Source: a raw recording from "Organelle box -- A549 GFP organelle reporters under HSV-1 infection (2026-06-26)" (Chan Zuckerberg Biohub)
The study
Live human lung adenocarcinoma cells (A549), each well carrying one GFP-tagged organelle marker, were left uninfected or infected with mCherry-tagged herpes simplex virus 1 (HSV-1) at MOI 3. The collection allows organelles to be compared with and without infection.

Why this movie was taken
It is one of 9 uninfected control fields (well A6) for the CLTA marker; 32 infected fields (wells B6, C6) share the marker, layout and fixed contrast. Four panels show one field. Top left: GFP-tagged CLTA (clathrin-coated vesicles), a maximum projection that may not span the cells' whole depth. Top right: label-free phase, reconstructed from brightfield, one plane. Bottom left: the virus's mCherry channel, one plane; no virus was added to this well. Bottom right: Hoechst (DNA), one plane, so nuclei at other depths may look blurred or faint. Spinning-disk confocal, 0.352 µm per pixel, each panel about 210 µm wide. Only 7 frames, at 0, 3, 6, 9, 12, 15 and 18 h after virus was added to the infected wells; cells can move, divide or detach unseen between frames. Fluorescence is shown with gamma 0.7 and the brightest parts can saturate; bleaching, drift and focus are uncorrected. Fields of one well may overlap. The field was not chosen for any event.

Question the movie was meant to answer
Without virus, how do the CLTA signal, the cells and their nuclei look over 18 h, and does anything change?

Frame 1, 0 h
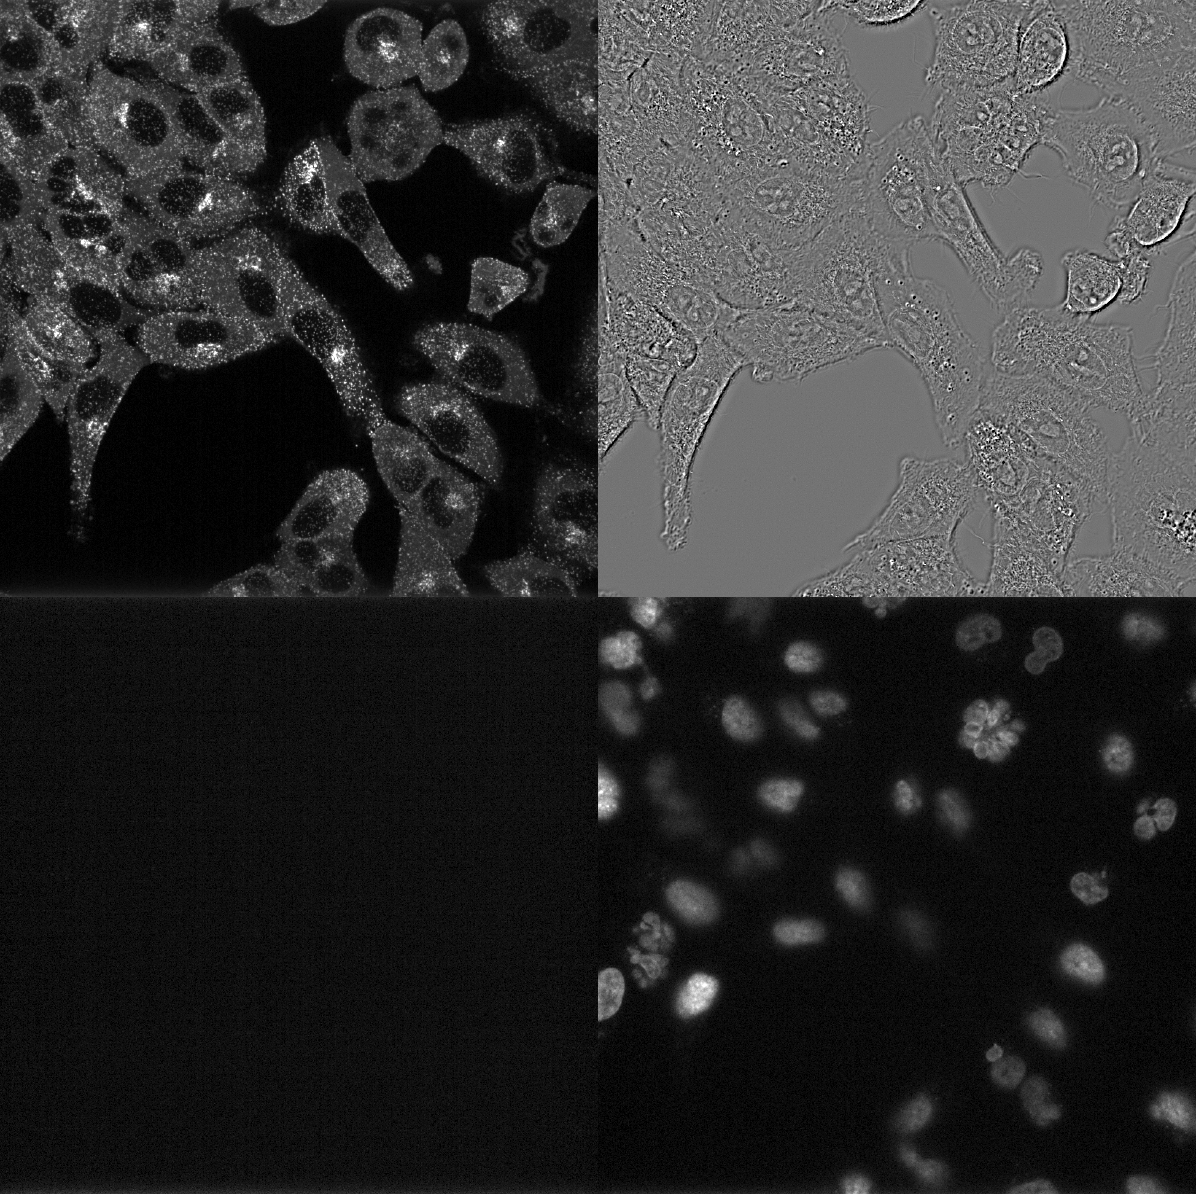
These A549 cells are using clathrin to bud cargo-carrying vesicles from their membranes. CLTA, a clathrin light chain, binds the heavy chains of three-legged triskelia, which assemble into coats. From other work, coats at the plasma membrane take up receptors over tens of seconds to minutes, while those at the trans-Golgi network and endosomes sort cargo toward lysosomes. Frames 3 h apart can therefore show only how clathrin is distributed, not single budding events. This uninfected well sets the baseline for judging any HSV-1 effect on that distribution.

At 0 h the machinery looks intact: CLTA forms fine puncta across the cells, probably coated pits and vesicles, and a dense cluster beside many nuclei, probably trans-Golgi and endosomal coats. The diffuse cytoplasmic signal is probably unassembled triskelia, and nuclei exclude it. The mCherry channel is empty, as expected without virus.

The cells form a spread, crowded patch with open substrate beside it, and a few compact cells are rounded or weakly attached. Most nuclei are smooth ovals, but several cells carry lobed or fragmented ones, including a rosette of many small lobes in one large cell. That cell still has spread cytoplasm and CLTA signal, so faulty chromosome segregation or mitotic slippage seems likelier than apoptosis, and virus cannot be the cause.

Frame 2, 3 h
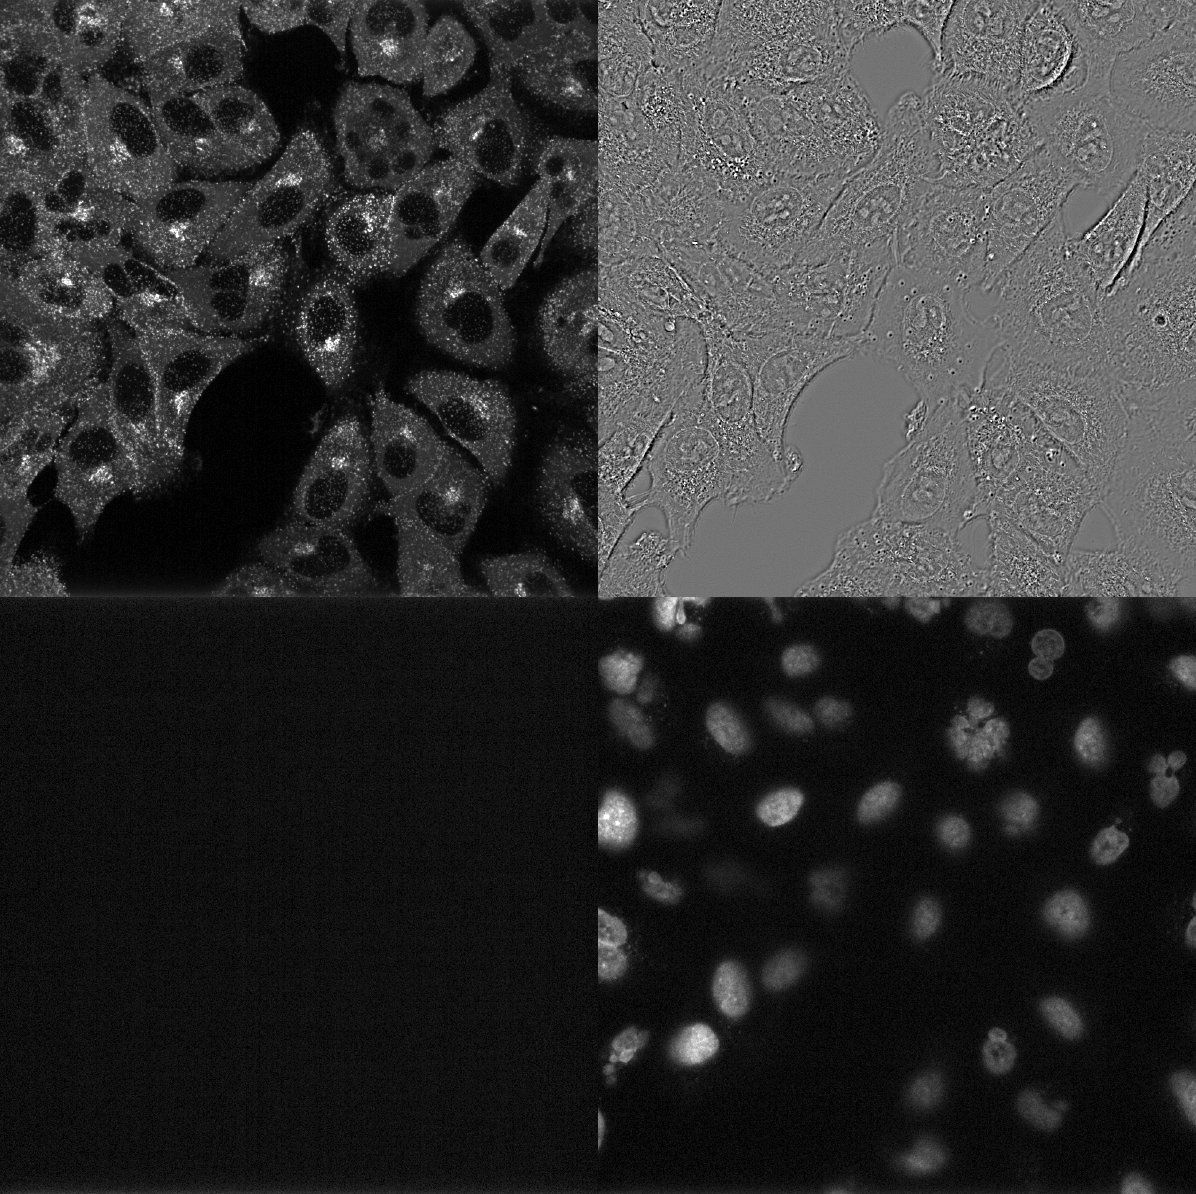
The uninfected cells are migrating and spreading into free substrate while keeping clathrin in the same two pools. Gaps on the right side of the patch have largely filled, and the front at the lower left has widened as its long, tail-like cell shortened and put out a broad lamella. This probably reflects actin-driven protrusion and new adhesions. Phase shows thin cytoplasm where CLTA is nearly dark, so some apparent gaps are flat lamellae holding little clathrin or lying outside the projection.

The two compact cells at the right have elongated and flattened, so they were viable and attaching rather than dying.

CLTA puncta and juxtanuclear clusters persist as cells change shape, suggesting coat assembly continues, though its rate cannot be read. The rosette nucleus also persists inside a well-spread cell, without shrinkage or blebbing, which strengthens the case against apoptosis. No mitotic figure is evident, and mCherry remains empty.

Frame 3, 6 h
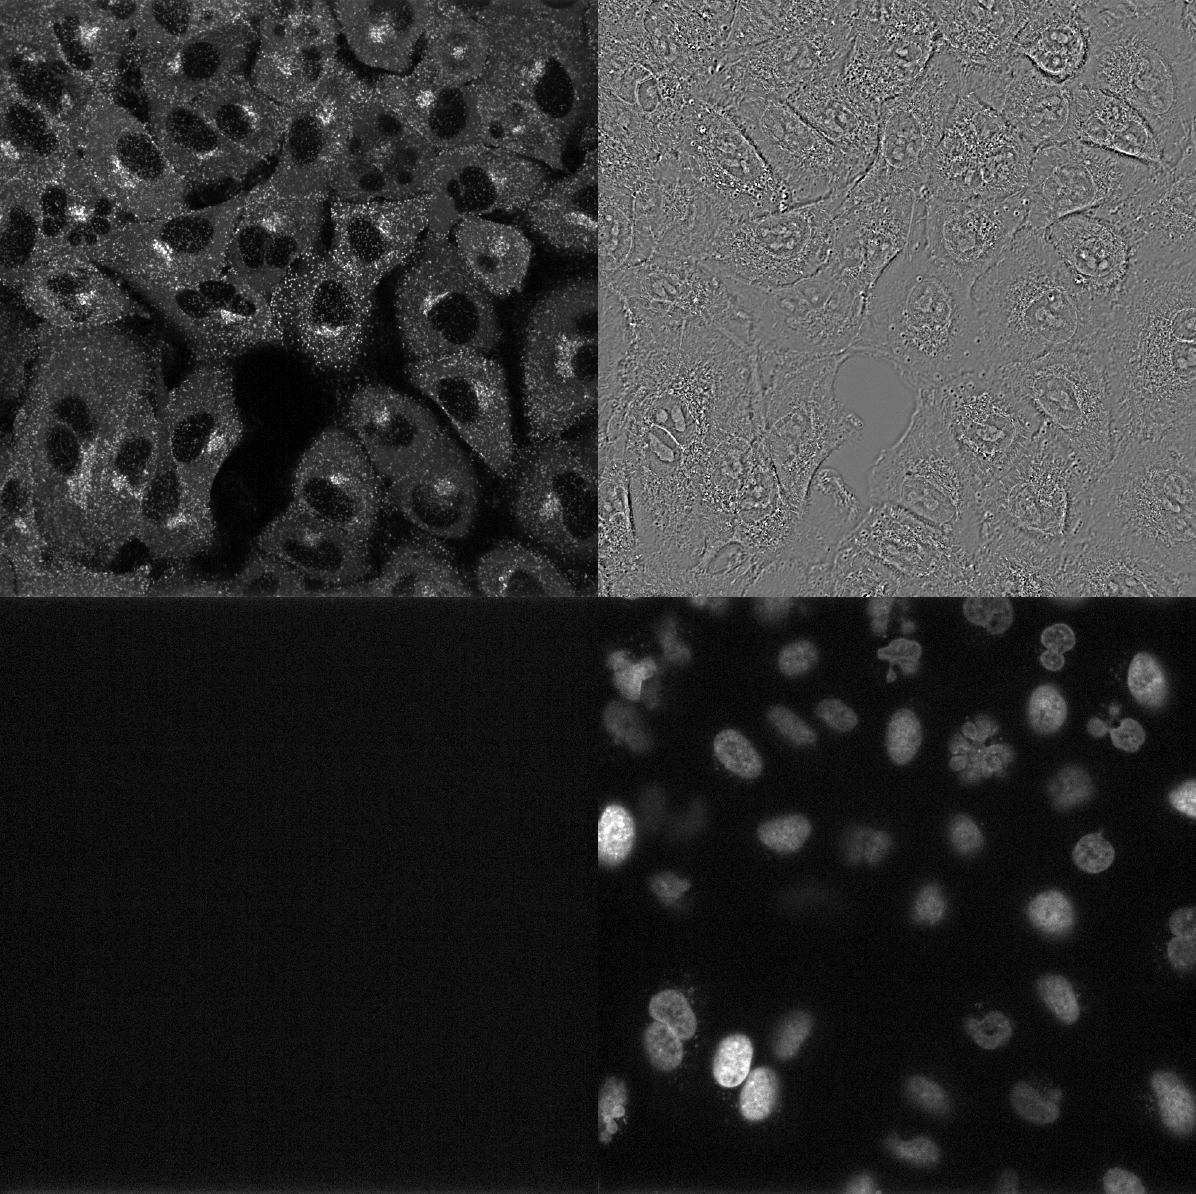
The uninfected cells are closing the remaining gaps collectively. The upper opening is now covered, and the lower one has shrunk to a small pocket as the left front advanced. Migration and spreading account for this without division: the two bright nuclei now touching near that front probably match two neighbours already present at 3 h, and no mitotic figure is visible, though a brief mitosis could be missed. Behind them, a very large cell with paired nuclei has probably moved in from the left edge, since a similar pair with Hoechst specks lay there before.

Phase again shows thin lamellae extending beyond the CLTA signal into the pocket, consistent with actin-driven crawling by flat, clathrin-poor edges. CLTA remains in puncta and juxtanuclear clusters, including in the large cell, so clathrin organization survives this movement.

The rosette persists, and other misshapen nuclei remain in spread cells, supporting stable nuclear abnormality over ongoing death. mCherry stays empty.

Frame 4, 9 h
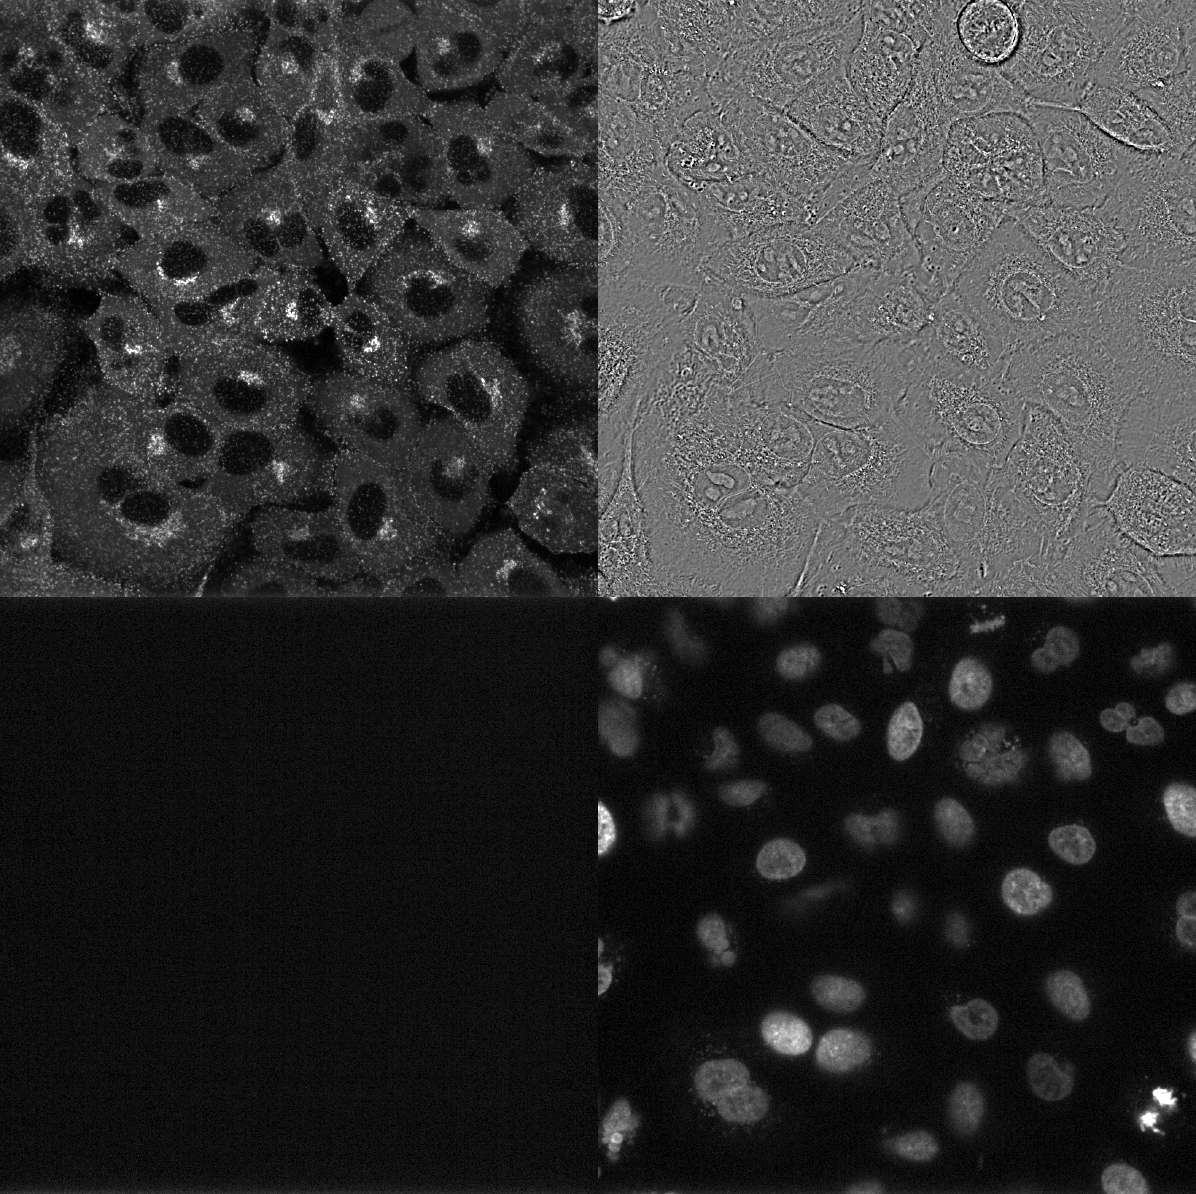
At least one uninfected cell has now entered mitosis. At the upper edge, a cell has rounded up around a narrow chromatin bar, a metaphase plate seen edge-on. A cell with a lobed nucleus and a bright CLTA cluster lay there at 6 h; if it is the same cell, an abnormal nucleus did not prevent mitotic entry. Its juxtanuclear CLTA cluster is no longer evident, consistent with Golgi dispersal in mitosis, though a rounded cell may rise out of the projection.

A division has probably also been completed unseen: where one cell with unusually bright CLTA puncta stood at 6 h, two smaller ones now flank the spot, each with a nucleus about half the earlier area and its own CLTA cluster.

At the lower right, two very bright, ragged chromatin clumps occupy an angular cell drawn back from its neighbours. CLTA is dark only over the clumps, with no nuclear shadow, and its cluster is broken into coarse spots. This favours an abnormal mitosis over death without proving it.

Migration has closed the last pocket: the bright-nucleus pair and the large binucleate cell both moved into or toward it. Other interphase cells retain CLTA puncta and clusters, and mCherry remains empty.

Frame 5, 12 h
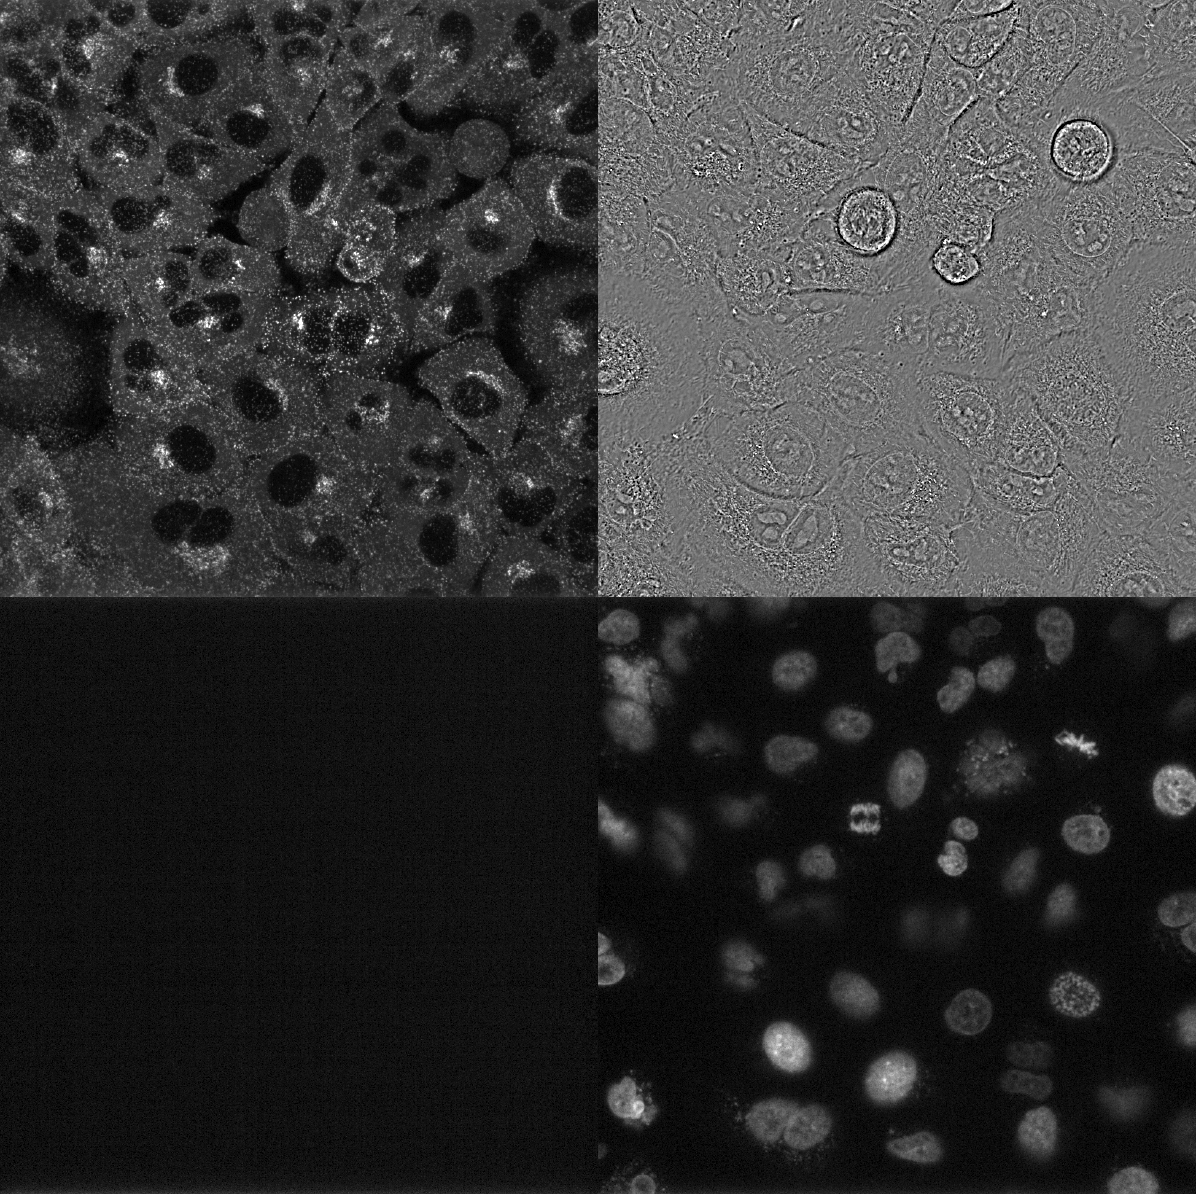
The uninfected cells are now cycling visibly, with three stages of mitosis present at once. One rounded cell is in anaphase, its chromatin split into two parallel plates, and another holds an irregular metaphase plate. A third cell, still flat, has a nucleus of granular, condensed chromatin, probably prophase, where a smooth nucleus lay at 9 h. The prophase cell keeps CLTA beside an excluded nucleus, while both rounded cells show nearly uniform CLTA with no cluster or nuclear shadow, which again fits mitotic dispersal of the Golgi-region pool.

Other cells have probably divided since 9 h. Toward the lower right, one lobed nucleus has been replaced by two parallel nuclei, each with its own CLTA cluster, in adjoining cells. Below the 9 h metaphase site, two nuclei with CLTA clusters have replaced a large interphase nucleus; together they hold about 0.8 of its Hoechst signal but four times that of the metaphase plate, so they are probably its daughters. The metaphase cell may instead have left the dim dumbbell-shaped nucleus nearest its site.

The bright clumps are gone; a kidney-shaped nucleus with a CLTA cluster lies there without debris, so that cell probably survived. Two compact nuclei lie in adjoining parts of a CLTA-bright cell, one part still rounded, where a single nucleus lay: perhaps a recent division, or stress. The rosette's Hoechst lobes have blurred, though CLTA-free lobes remain, and mCherry remains empty.

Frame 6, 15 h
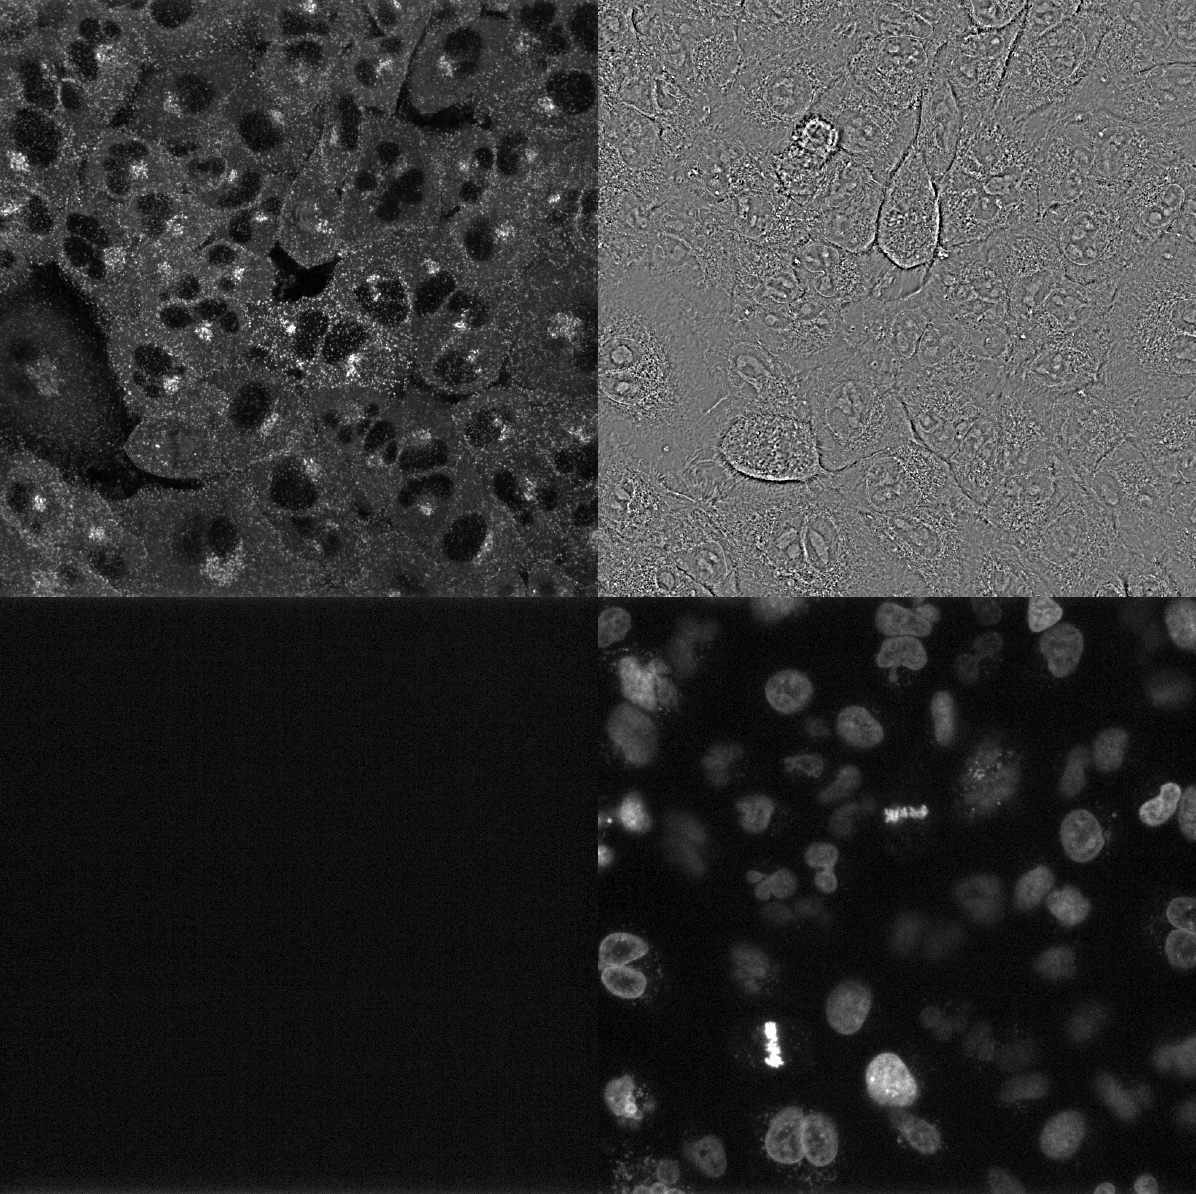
The uninfected cells keep dividing: the mitoses seen at 12 h have moved on and two new cells have reached metaphase. Two nuclei with CLTA clusters lie at the earlier metaphase site, two more at the anaphase site, and two smaller interphase nuclei straddle the prophase site, so all three cells have probably divided. Of the new metaphases, the lower is probably a member of the bright-nucleus pair, whose partner stays in interphase; the other probably came from the oval nucleus below the upper gap.

Both are tapered rather than fully rounded. A CLTA-dark gap has opened beside the upper one as it drew back, but phase shows mostly fibrous, thin cell material there and at most a sliver of bare substrate. The lower cell keeps scattered puncta, and CLTA is dark at the plate but about a tenth brighter in a lens on each side than in outer cytoplasm. That fits clathrin on the spindle, where it is known to bind kinetochore microtubules (PMC13400153). The upper cell has a bright CLTA patch beside its plate, which could be spindle-pole or leftover Golgi-region clathrin, or an overlapping neighbour.

One refractile body with a bleb-like edge sits at the upper left with little Hoechst or CLTA signal of its own, perhaps a dying or blebbing cell. The rosette cell stays spread, and mCherry remains empty.

